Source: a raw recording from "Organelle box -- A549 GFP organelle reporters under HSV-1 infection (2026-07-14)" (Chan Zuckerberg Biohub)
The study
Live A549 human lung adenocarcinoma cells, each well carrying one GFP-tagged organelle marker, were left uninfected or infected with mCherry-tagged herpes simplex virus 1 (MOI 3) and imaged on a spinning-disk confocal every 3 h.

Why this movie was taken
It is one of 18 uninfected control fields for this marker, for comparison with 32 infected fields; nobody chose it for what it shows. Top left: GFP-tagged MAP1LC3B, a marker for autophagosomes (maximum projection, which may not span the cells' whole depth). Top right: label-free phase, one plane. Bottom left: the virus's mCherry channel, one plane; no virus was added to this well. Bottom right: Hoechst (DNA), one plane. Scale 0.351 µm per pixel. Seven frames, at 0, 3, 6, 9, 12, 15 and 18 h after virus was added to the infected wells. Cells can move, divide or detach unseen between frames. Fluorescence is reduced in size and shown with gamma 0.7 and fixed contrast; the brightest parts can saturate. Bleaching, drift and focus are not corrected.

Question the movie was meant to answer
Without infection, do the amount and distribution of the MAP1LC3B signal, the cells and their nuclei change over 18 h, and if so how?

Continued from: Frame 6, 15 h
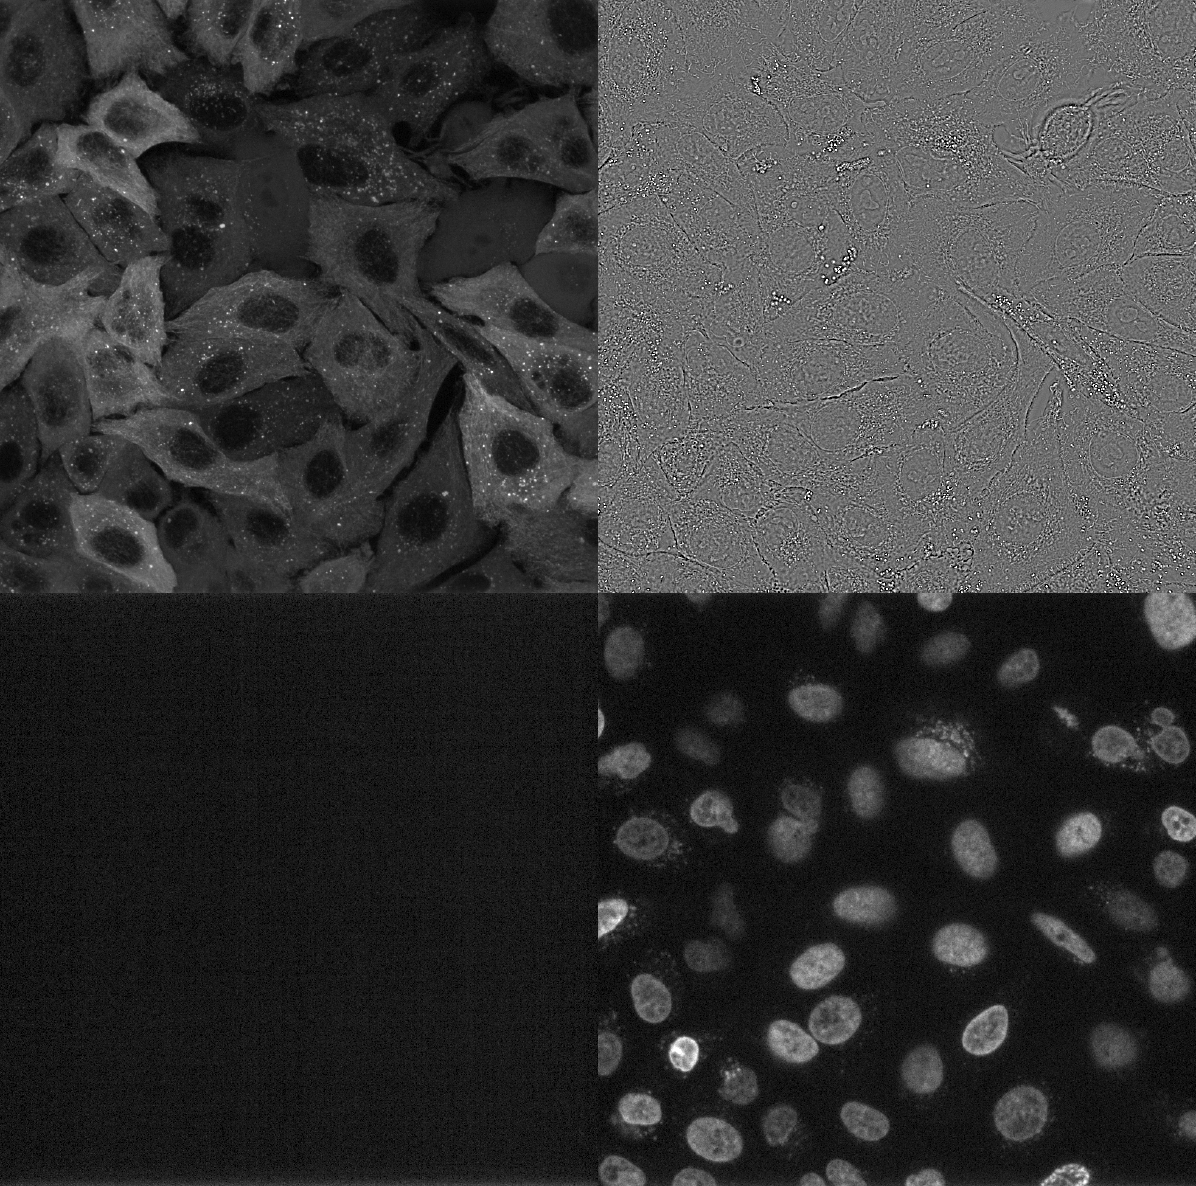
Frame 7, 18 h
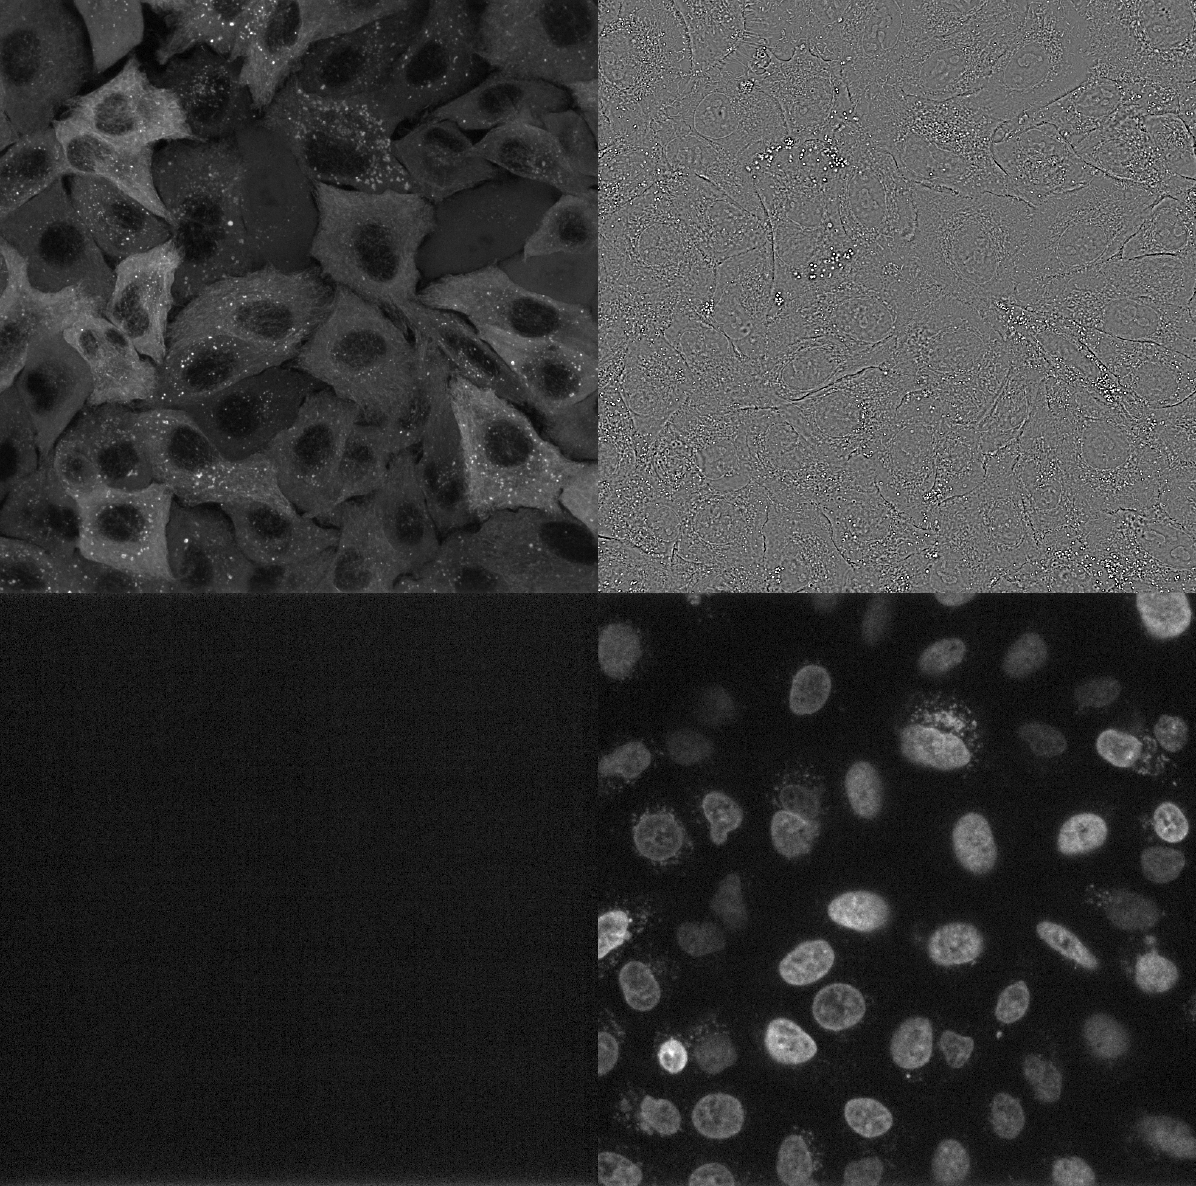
The culture ends near confluence and still dividing, with no shared autophagic response after 18 h. The upper-right metaphase cell has been replaced by two adjacent spread cells with dim, similar nuclei, almost certainly its daughters. They carry only a few faint LC3 puncta, hardly denser than in the metaphase cell. Their mother was also sparse before it rounded, so this division is only weak support for a return of autophagosomes after mitosis. In the lower part of the field, smaller paired nuclei replace single ones in probably two more cells. One of these nuclei is irregular and a DNA fragment lies near its partner, consistent with continuing segregation errors.

LC3 still fluctuates independently: large puncta return in the bright lower-left cell and gather beside the nucleus of a mid-left cell. The heavily punctate cell still has many bodies and conspicuous Hoechst specks, but its punctate LC3 is down by about 70% from 0 h, with no further loss since 15 h. It has cleared its load slowly and partly.

The long-rounded cell has lost its angular spread outline. It now shows as a small rounded outline around its compact bright nucleus, pressed against or lying within a larger neighbour. It could lie beneath or above that cell, have been internalised, or be dying; the single DNA plane and projected LC3 do not decide.

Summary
Basal autophagy in these A549 cells continues alongside migration and division. Soluble GFP-LC3B is normally lipidated onto forming autophagosomes, then partly degraded after lysosomal fusion; a puncta load therefore reflects formation minus clearance, not flux. At 0 h, cells range from mostly diffuse LC3 to one packed with large puncta. Metaphase cells at 0, 12 and 15 h have mostly diffuse LC3. The apparent daughters of the first two carry clear small puncta by the next frame; those of the third, from a mother with few puncta, scarcely do. Division and spreading raise cell cover from about half to four fifths of the field. Puncta rise and fall in individual cells: the bright lower-left cell gains large ones at 12 h, loses most at 15 h and regains them by 18 h. The lower-central cell's dense group declines through 9–12 h and has largely gone by 15 h. The heavily punctate cell loses about 70% of its punctate LC3 by 15–18 h; half of its diffuse signal also goes, but mainly before 9 h, so slow clearance probably contributes beyond dimming.

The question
The movie answers this partly. Cells and nuclei clearly change: 0, 9 and 18 h show growth toward confluence, with visible nuclei rising from about 35 to 53, though migration and focus contribute. Most nuclei remain intact, but lobed nuclei and small satellite DNA bodies persist. There is no field-wide shift into puncta. The number of detected puncta stays near 1,250 while cell area grows by about 70%, so puncta per cell area fall by about two fifths, mostly by 9 h, and puncta per visible nucleus fall too. Diffuse LC3 per area drops by about a fifth, although the field's total signal rises as cells fill it. Three other uninfected fields, one from this well and two from another, also show lower puncta density at 18 h than at 0 h. Thinner spreading, overlap, bleaching and focus could produce part of this, so it is not proof of less autophagy. It does argue against a general rise. Static frames give no flux.

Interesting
First, LC3 becomes mostly diffuse in metaphase, and puncta return within 3 h in two of three divisions. I am moderately confident of the pattern, less of its cause, partly because a rounded cell is thick and can hide puncta. Early omegasome markers show that autophagosome synthesis is repressed in mitosis (PMC7138195), whereas others find fewer LC3 puncta but active flux (PMC5129964). Imaging ATG13 or WIPI2 every few minutes would separate these better than LC3.

Second, the heavily punctate cell's LC3 bodies dim while its perinuclear Hoechst specks become more conspicuous by 15–18 h. LC3-positive bodies may mature into lysosomes that collect dye, but at 12–15 h the specks do not coincide with LC3 bodies, so the two may mark different compartments. Confidence is low, because focus, projection and mitochondrial DNA could also explain this. LAMP1 or LysoTracker, a mitochondrial marker and Hoechst z-stacks would test it.

Third, a rounded cell with an interphase nucleus stays unspread for 12 h, is angular and flat at 15 h, and ends as a small rounded outline overlapping a larger neighbour. It could be spreading late, dying or being internalised; an internalised cell can stay viable (PMC7563411). Confidence in internalisation is low. Between 12 and 15 h two other neighbours also lose their visible boundary and seem to share two nuclei, by fusion or overlap. Membrane-labelled z-stacks and a caspase reporter would settle both.

